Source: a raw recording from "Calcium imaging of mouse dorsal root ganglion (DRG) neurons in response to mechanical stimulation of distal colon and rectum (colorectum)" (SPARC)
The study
The authors removed mouse colorectum with its spinal nerves and T12 to S1 DRGs, kept them in Krebs solution at 32–34°C, and recorded neurons during mechanical and then chemical stimulation of the colorectum, to characterise colorectal afferents and map their positions in the ganglia.

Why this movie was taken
It is one of many routine recordings covering ganglia and stimuli; it was not chosen for what it shows. It films the S1 DRG of mouse 20200917 (saline group), still connected to the colorectum. VGLUT2 sensory neurons express GCaMP6f (brighter when calcium rises). By its file name, the stimulus is graded colorectal distension (steps from 15 to 60 mmHg); onset times are not recorded. Only a small share of the neurons serve the colon. Left: widefield fluorescence, reduced in size. Right: the same field, aligned, showing each spot's rise over baseline relative to its surroundings (black none, white 8%), lightly smoothed; whole-field changes are hidden, and movement, focus shifts, debris or dust can light it up. The 175 frames are one in 7 of 1225, so brief events can be missed. No clock or scale.

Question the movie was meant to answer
Do any neurons in this ganglion change their calcium signal during colorectal distension, and if so which, where and when?

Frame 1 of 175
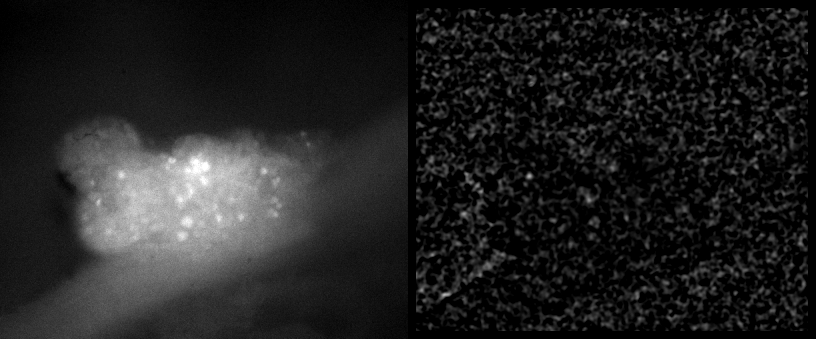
The S1 dorsal root ganglion houses the cell bodies of sensory neurons, each sending one axon branch out to the periphery and another toward the spinal cord; here a minority still reach the colorectum. In colorectal afferents generally, distension stretches the gut wall and opens mechanosensitive channels in the endings, and the resulting action potentials travel to the ganglion. When spikes invade the soma, voltage-gated calcium channels open and GCaMP6f brightens, then dims over about a second or more as calcium is pumped out. Graded pressure should therefore show which neurons serve the colon and whether they have low or high thresholds.

For now the ganglion appears quiet. A few dozen round somata stand out, including a tight cluster near one margin, above a haze probably coming from out-of-focus neurons and the tissue's own fluorescence. Their steady brightness cannot be read as firing: it may reflect strong GCaMP6f expression, shallow position, or high resting calcium in stressed or injured cells. The rise-over-baseline map is mostly noise; one faint point within the ganglion is too weak to call a response, and the streaks along the tissue edge below it suggest slight movement. No neuron can yet be identified as a colorectal afferent.

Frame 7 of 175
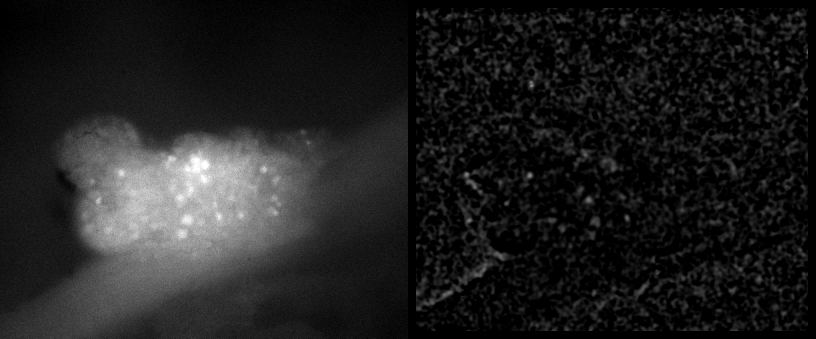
The ganglion stays quiet: no soma shows the abrupt rise and slower fall expected when a burst of spikes loads it with calcium. The faint point noted earlier sits on a bright soma toward the lobed end and persists with little change, so it is more than random noise. A few other bright somata, including some in the cluster, carry similar weak signals.

Because these signals were there from the start and have no visible onset, they do not mark a distension response. These neurons may hold slightly raised resting calcium that later settles, but gradual bleaching or a small focus offset in the brightest cells could look the same. The lasting streaks along the ganglion and nerve edges favour at least some positional offset. Either the colon is not yet distended, or its afferents here are silent, below detection or out of focus.

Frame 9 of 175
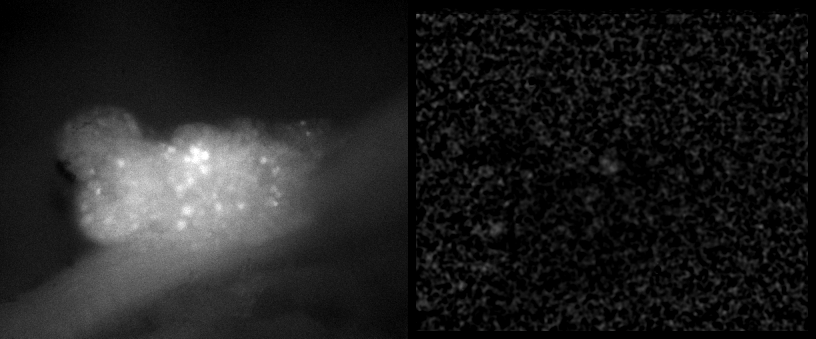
The ganglion is carried away from its nerve trunk as a whole, with no neuron visibly firing. Its somata and the adjoining trunk shift together by about a soma's width between frames 7 and 9, keeping their spacing, so the tissue is being carried rather than its cells changing shape. A filling colorectum could do this by pulling on the attached nerves. Another recording of this ganglion under the same stimulus shows a similar shift at nearly the same frame, so a timed event such as the first pressure step is likelier than random bath flow or settling, although pressure was not recorded.

As the tissue moves, the weak signals on bright somata and the streaks along the ganglion and nerve edges fade together. Calcium clearance would dim the neurons but not the edges, so the earlier idea that these cells were settling from raised resting calcium now looks less likely than a positional or focus offset.

A faint, diffuse patch persists over the tight cluster of somata, and a weak spot shows near the lower lobe's margin. Neither has the sharp onset of a burst or can be assigned to one cell, so no colorectal afferent is identified yet.

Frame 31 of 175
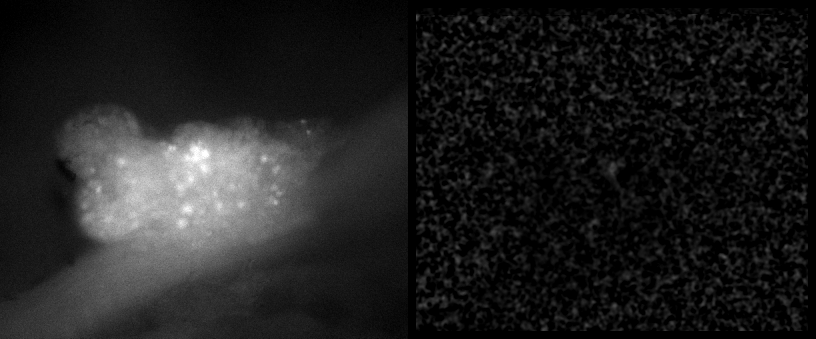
The ganglion remains quiet over this longer stretch: the somata and nerve trunk hold nearly the same positions, and no neuron brightens abruptly and then decays as it would after a burst of spikes. With the tissue this steady, a strong, sustained response in a shallow soma should have stood out, although brief or weak firing could still be missed.

The faint patch at the edge of the tight cluster comes and goes at about noise level, without a clear onset, and the weak spot near the lower lobe flickers and sinks into the noise. Slow calcium decline, bleaching or a small focus drift could each explain that fading; none requires colonic input.

The ganglion stays where the last shift left it for over 20 frames, about 4 s if the recording lasts 30 to 35 s. If that shift marked the lowest pressure step, pressure has probably been held throughout, and the colorectal afferents in view, if any, are below threshold or firing too weakly to detect.

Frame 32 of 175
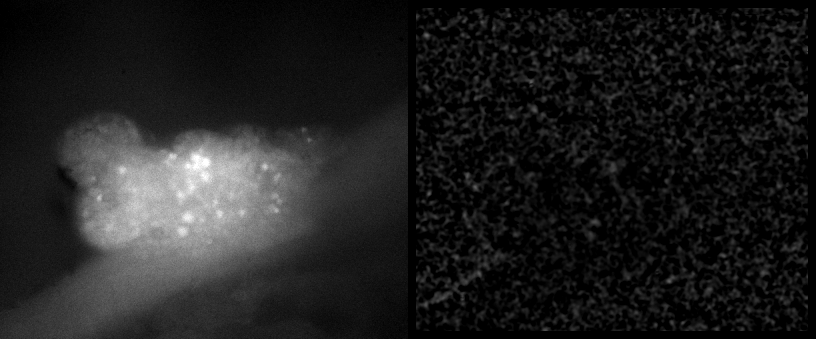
The ganglion is abruptly carried back toward its nerve trunk after a long still stretch, and no neuron responds visibly with it. The somata all shift by nearly a soma's width and keep their spacing, so the tissue moves as a block rather than swelling or deforming. It regains most of the distance lost around frame 8, so the displaced position lasted about 24 frames, or 4 to 5 s if the recording lasts 30 to 35 s. In this kind of preparation each pressure step is held for 5 s (PMC6513768), so the jolt more probably marks release of the first step than the start of one. Another recording of the same ganglion returns at nearly the same frame, which argues against a random bump, but pressure itself was not recorded.

The bright somata look slightly crisper, as expected from a small focus change, and none gains brightness on its own. The faint patch beside the tight cluster stays near noise, and the new streak along the nerve trunk's edge is best read as imperfect alignment, not axonal calcium. If a low-pressure step has just ended, visible afferents did not fire strongly during it or at its release.

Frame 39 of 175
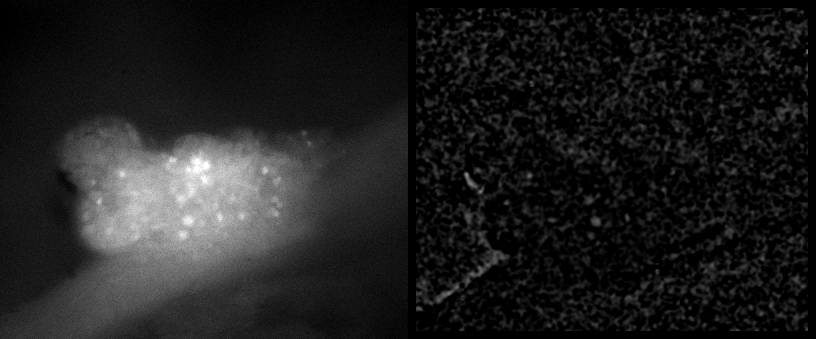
The ganglion is now being carried slowly, and two somata brighten weakly as it goes, but this is not convincing firing. After the jolt, the lobes and somata creep a little further toward the trunk with their spacing kept, as relaxing tissue would, until they lie almost where they did at the start. The rise-over-baseline signal builds over the same frames along the lobe edges and where the lower lobe meets the nerve trunk, so the ganglion and trunk may be tilting or shifting slightly against each other.

One brightening neuron is a bright soma between the tight cluster and the trunk, the other a bright soma near the base of the upper lobe. Their signals outlast the noise, so a slow calcium rise is possible. However, they lack an abrupt onset, grow alongside the edge streaks, and resemble the weak signals these regions showed in the opening frames, when the tissue lay in nearly the same place. Focus or position therefore explains them better than afferent firing, the more so if pressure has been released. The patch beside the cluster has faded into the noise.

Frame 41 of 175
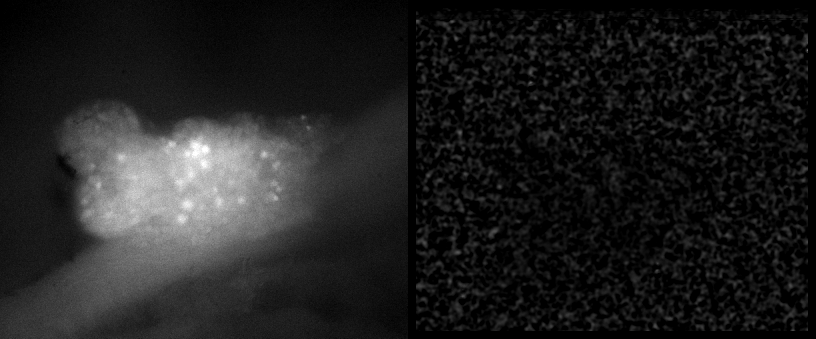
The ganglion is carried away from its trunk again, more than a soma's width in two nearly equal steps, and the two candidate neurons lose their weak signals as it goes. Lobes, somata and nerve trunk travel together with spacing kept, reversing the jolt and creep. The movement repeats the one at frames 7 to 9, some 32 to 33 frames later and farther, as a second, stronger pressure step would produce by tugging on the attached nerves. Another recording of this ganglion moves at nearly the same frame, so a timed stimulus is likelier than bath flow or slow recoil, although pressure was not recorded.

The neuron between the tight cluster and the trunk is only faintly raised midway and then sinks into the noise, in step with the streaks along the lobe and trunk edges. Calcium clearance would not dim the edges, so this shared fading favours tilt or focus change over afferent firing. The somata also look slightly softer, which fits. A small calcium signal masked by the movement is still possible, but no neuron shows a distension response yet.

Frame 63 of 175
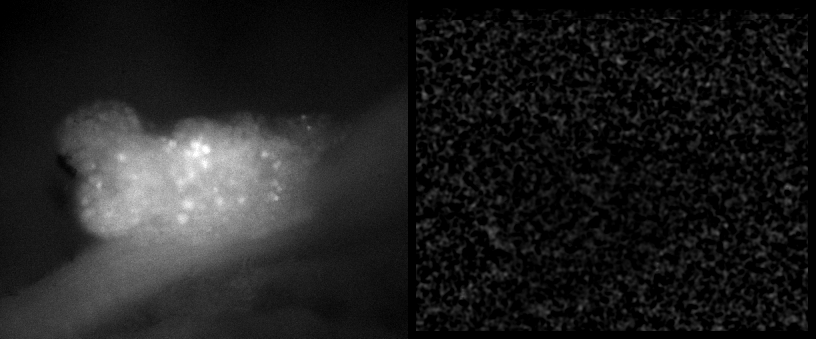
A neuron near the base of the upper lobe now gives the best candidate for a calcium transient so far. It is not the bright soma flagged there earlier but a dim one about two soma widths away. Its calcium signal climbs from frame 44, peaks at 46 about 6% above its usual level, declines over the next few frames and is gone by 51. This quick rise and slower fall is what a short spike burst followed by calcium clearance would give. The tissue is still throughout and the rise is compact, so movement or focus explains it poorly, though passing debris cannot be excluded.

The transient begins about 4 frames, under a second, after the ganglion started to be carried away. If that shift marks the second pressure step, the cell could be an afferent that fires early in the step and then falls silent; one event cannot exclude spontaneous firing. Drive sustained through the hold is not evident.

The signal at the lower lobe's margin flickers on without this neuron, once strongly. It lies on a tissue edge and rises with displacement, so focus or tilt explains it better than calcium. No other neuron responds clearly up to frame 63.

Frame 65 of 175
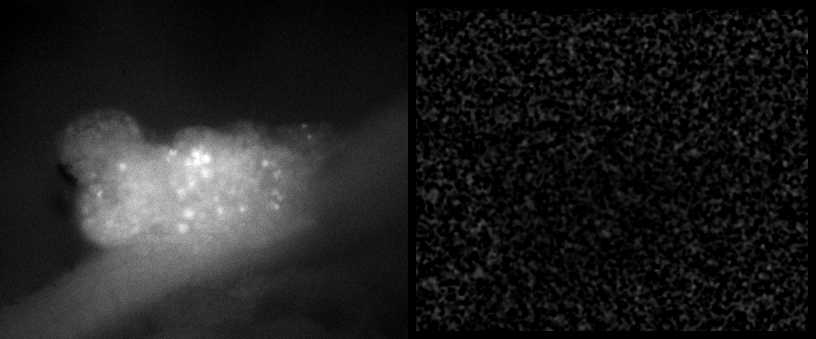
The ganglion is jolted back toward its nerve trunk, and no neuron responds to the movement itself. It holds still through frame 64, then lobes, somata and trunk move together by about a soma's width within a single interval, as at frame 32. The displaced position again lasted about 24 frames, close to a 5 s pressure step, so this jolt probably marks release of a second step rather than the start of one. Another recording of this ganglion repeats the timing, which makes random bumps unlikely.

A dim soma between the tight cluster and the trunk is raised by a few percent at frame 64 alone, just before the jolt. The rise is compact and the tissue is still, so a brief spike burst late in the step is possible, but a single frame is weak evidence.

Several somata look crisper after the move, as a small focus change would produce. The candidate neuron near the base of the upper lobe stays dark. The faint signal at the lower lobe's margin weakens with the movement, which again suggests position rather than calcium.

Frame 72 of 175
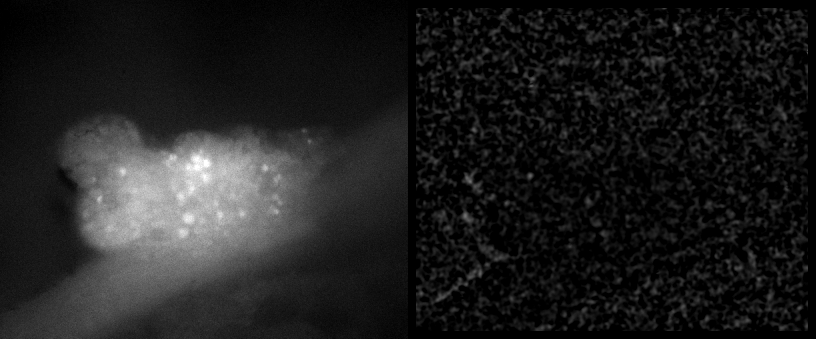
A dim neuron between the tight cluster and the trunk gives a small calcium transient while the ganglion creeps on. It rises abruptly at frame 69 by about 5%, declines over the next few frames and is near baseline by 73, as a short spike burst followed by clearance would look. It is not the bright soma that seemed to brighten after the first jolt, which lies nearly two soma widths away, but the cell briefly raised at frame 64. Recurrence in one place makes random noise less likely.

The ganglion moves toward its trunk by roughly half a soma's width in all, with spacing kept, as tissue relaxing after a released pull would. Streaks along the lobe and trunk junction build with it, and the bright soma near the base of the upper lobe becomes faintly visible, as it did each time the tissue lay here. Those signals fit tilt or focus. The dim neuron's do not, because it rises suddenly and fades while the tissue continues to creep.

If pressure was released at frame 65, this transient falls between steps. It could be an after-discharge or spontaneous firing as easily as a mechanical response.

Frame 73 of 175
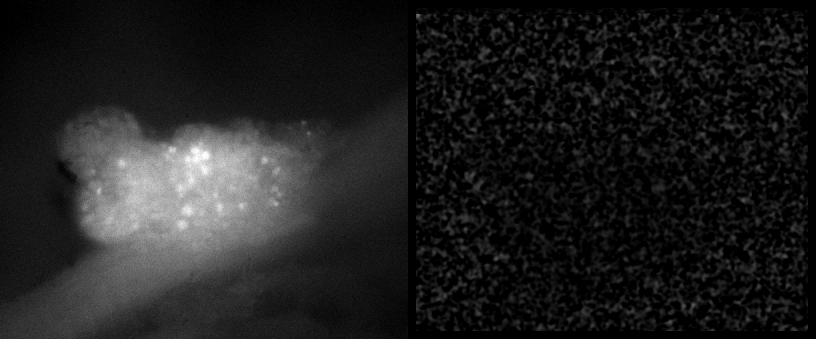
The ganglion is carried away from its trunk by about a soma's width in a single interval, reversing the latest jolt and creep, and the weak neuronal and edge signals vanish with it. Lobes, somata and trunk keep their spacing. This is the third such move, after frames 8 and 40 to 41, at a spacing of 32 to 33 frames. The tissue has rested in the displaced position for about 24 frames each time and near the trunk for only about 8. If the recording lasts 30 to 35 s, the longer stretches last 4 to 5 s, close to the 5 s pressure steps used in this kind of preparation (PMC6513768). The move therefore more probably marks the start of a third step than the release of one, although no pressure trace confirms it.

The bright soma near the base of the upper lobe falls to noise together with the edge streaks. Calcium clearance would not dim the edges, and its soma softens along with others, so a focus change explains this loss better. No neuron brightens at the move itself, and a response later in the hold remains possible.

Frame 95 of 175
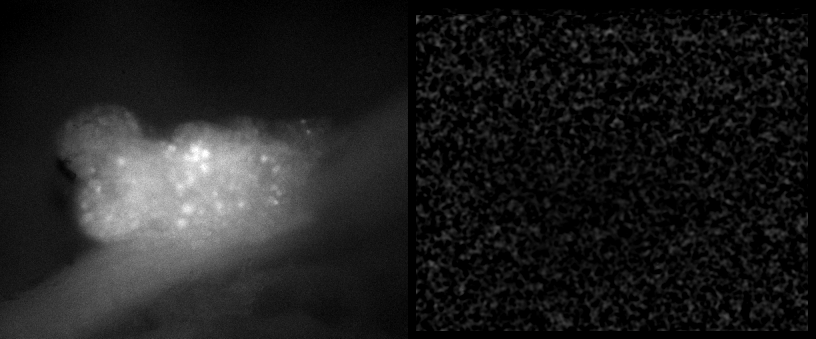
The dim neuron between the tight cluster and the nerve trunk fires again, giving the cleanest candidate calcium transient so far. A compact, soma-sized rise of about 5% appears abruptly at frame 87, declines through 89 and is near noise by 95. A short burst of spikes followed by calcium clearance would give this quick rise and fade. It matches the position of the cell that rose at frame 69, although the whole ganglion has since been displaced by about a soma's width. The signal thus travels with the tissue, which argues against dust on the optics, and the still tissue and dark edges argue against movement or focus.

The transient comes 14 frames, about 2.5 s, after the last move. If that move began a third pressure step, the cell fired in the middle of it. However, its earlier transient fell between suspected steps and nothing marks the moment of this one, so irregular spontaneous firing fits at least as well as a response to pressure.

No other neuron rises clearly, and the candidate near the base of the upper lobe stays quiet through this hold.

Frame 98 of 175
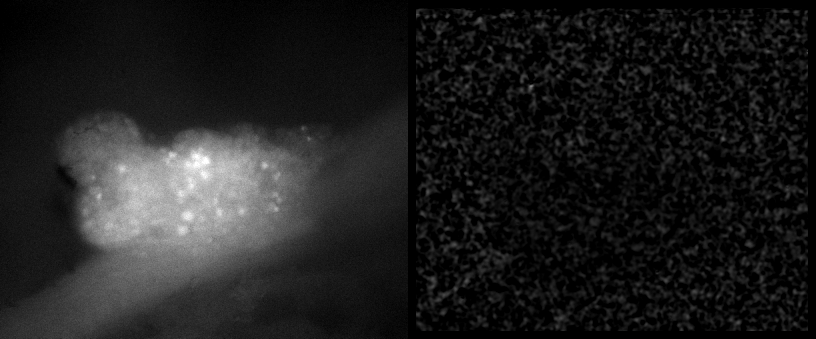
The ganglion is jolted back toward its nerve trunk a third time, and no neuron visibly responds. It starts to move by frame 97, then lobes, somata and trunk shift together by roughly two-thirds of a soma's width, keeping their spacing. The jolt falls 33 frames after the last and ends another displaced stretch of about 24 frames. Another recording of this ganglion follows the same timetable, so this is probably release of a third timed pressure step, although the pressure itself was not recorded.

The somata look crisper, again fitting a small focus change. A tiny spot near the upper lobe and faint streaks beside the lower lobe and trunk appear only with the movement, so misalignment explains them better than calcium. Both candidate neurons remain at noise level. If pressure has just dropped, colorectal afferents in view show no discharge at its release, though a delayed rise remains possible.

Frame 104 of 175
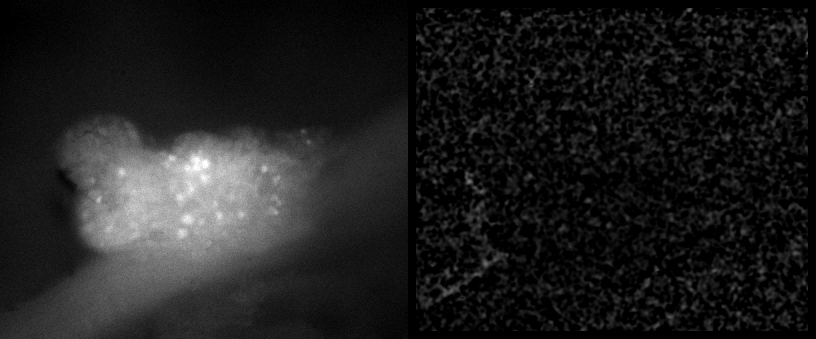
The ganglion yields slowly after its third jolt, and one small spot brightens briefly as it does. Lobes, somata and trunk creep together toward the trunk by less than half a soma's width, as they did after the earlier jolts, which fits tissue relaxing once a pull is released. Signals along the lower lobe's outer margin and the trunk junction build from frame 99 and persist. Because they follow tissue boundaries rather than somata, tilt or slight misalignment explains them better than calcium in axons.

A compact point near the ganglion's tapering end rises abruptly at frame 100, by about 9% over a dim background, holds at 101 and drops to about 3% by 102. A short spike burst in a small neuron could do this just after a pressure step ends. However, no distinct soma is visible there, the region is dim and noisy with occasional single-frame spikes, and the tissue is moving, so debris or noise remains possible.

Neither earlier candidate neuron responds clearly in these frames.

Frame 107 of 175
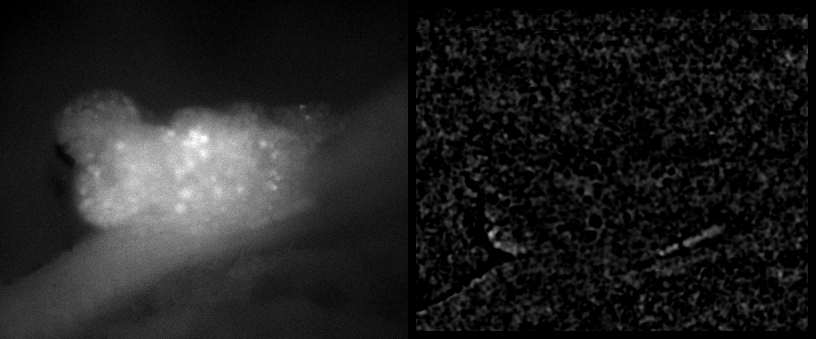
The ganglion is carried away from its trunk a fourth time, much farther than before, and no neuron visibly fires. It starts moving by frame 105, has jumped nearly three soma widths by 106, then slips slightly back by 107; somata keep their spacing. The move comes on the same 32 to 33 frame timetable as the earlier ones, so it probably marks the start of a fourth pressure step. Its size fits the strongest distension, since the protocol climbs to 60 mmHg, although the earlier displacements did not grow evenly. The colorectum or nerves may also have shifted in the mount.

The lower-lobe and trunk signals disappear as the movement begins, then reappear more strongly along the lobe tip and trunk border. Somata soften throughout, and faint rings, not filled cell bodies, surround several of them in the rise-over-baseline map. This pattern fits defocus and relative tilt, not calcium entry. The blurring comes just when a high-threshold afferent would be most likely to fire, so silence here is less informative than in still, focused stretches.

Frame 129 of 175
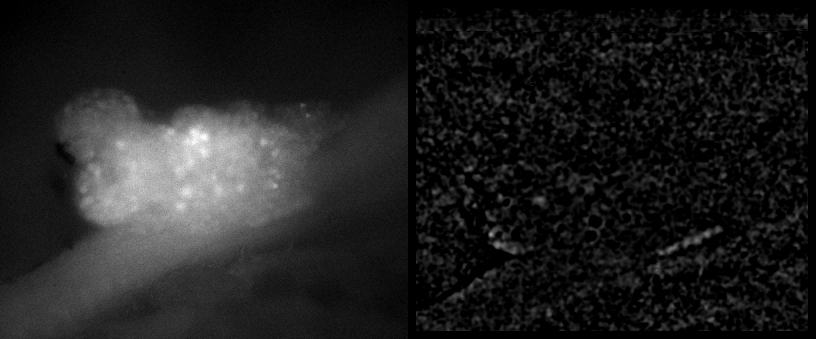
The ganglion stays almost still in its displaced, defocused position, with no neuron firing clearly. The signals along the lower-lobe tip and trunk border persist from frame 107 to 129, as do faint rings around several somata. Calcium loaded by a burst should have cleared over this stretch, so their persistence supports a lasting change in position, focus or tilt left by that large move.

One faint, soma-sized patch emerges between the lower lobe and the tight cluster from about frame 122 and is strongest at 129, a few percent above its usual level. It is filled rather than ringed, and neither tissue position nor sharpness changes as it appears, so a slow calcium rise in a deep or blurred neuron is possible. But it is no stronger than the largest artefacts and matches no distinct soma.

If the large move began the fourth and strongest pressure step, the hold has lasted about 24 frames and the patch appears late in it. A slowly recruited afferent could do that, but so could spontaneous activity. Two earlier candidates, near the lobe base and between the cluster and the trunk, do not rise, although blurring would weaken them.

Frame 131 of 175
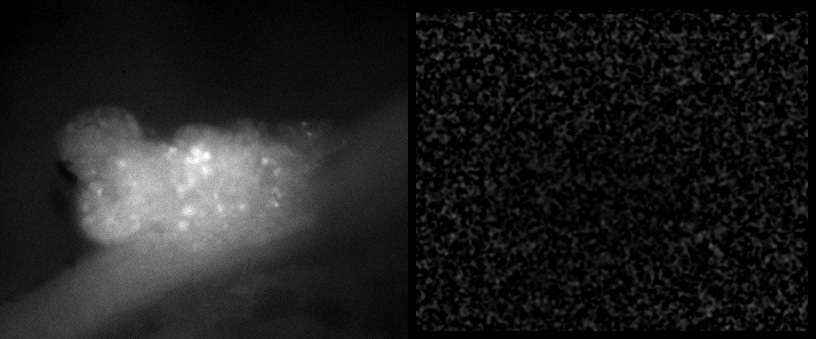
The ganglion returns toward its nerve trunk a fourth time, and no neuron visibly responds. Lobes, somata and trunk move together by about one and a half soma widths by frame 130, then about half a width further by 131, keeping their spacing. The displaced position lasted about 24 frames, as in the three earlier cycles, and another recording of this ganglion returns at the same moment. Four displaced stretches of 4 to 5 s match the four pressure steps of this protocol, so this is probably release of the last and strongest step, although the match rests on timing alone.

The lobe-tip and trunk-border signals, the rings around somata and the faint patch all weaken at frame 130 and are gone by 131, while the somata sharpen. For the rings and edges this confirms a focus or tilt effect. For the patch it decides less: calcium could have fallen with pressure, or the cell may simply have left the blurred plane in which it showed. No neuron rises at the return.

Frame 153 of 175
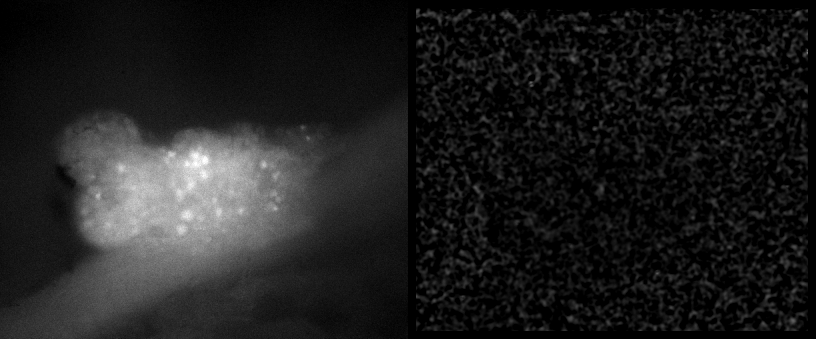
The ganglion holds nearly still after its fourth return, and no neuron responds visibly. Lobes, somata and trunk creep together toward the trunk by less than half a soma's width until around frame 143, then stay in place to 153, as tissue would when relaxing after a released pull. No new move away from the trunk comes near frame 138, about 8 frames after the return.

That absence supports the stepped account. The protocol has four pressures, and four displaced stretches have passed, so the series has probably ended and the colorectum is probably unloaded. Another recording of this ganglion likewise shows no fifth displacement.

Faint signals return along the lower lobe's edge and near the trunk border, but trace tissue boundaries rather than somata. Both earlier candidate neurons stay at noise level. With the tissue so steady, a strong, sustained discharge in a shallow soma should have been seen, so this stretch is a quiet reference for rest rather than a test of distension. Brief or weak firing, or activity in deep neurons, could still be missed.

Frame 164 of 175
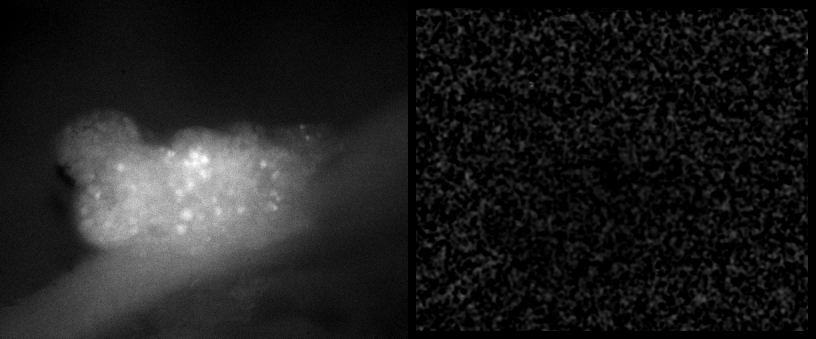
The ganglion stays nearly still, and one neuron just below the tight cluster, on its trunk side, may be carrying a small calcium rise. A compact, soma-sized signal, already faintly visible at frame 153, is clearest at 157, fades through 159 and 160 and is lost by 162. Because it stays in one place with the tissue steady and no strong edge signals, weak firing is possible. But it reaches only 1 to 2% and barely exceeds noise, so a small focus drift could also explain it. It is not the neuron that lit up at frames 69 and 87, which lies several soma widths closer to the trunk.

The signal comes more than 20 frames after the fourth return. If the last pressure step ended then, this is not an onset response, and spontaneous firing would be the likelier source if it is real. No further jolt is evident by 164; the somata only soften and shift by a fraction of their width, as expected if the stimulus series is over.

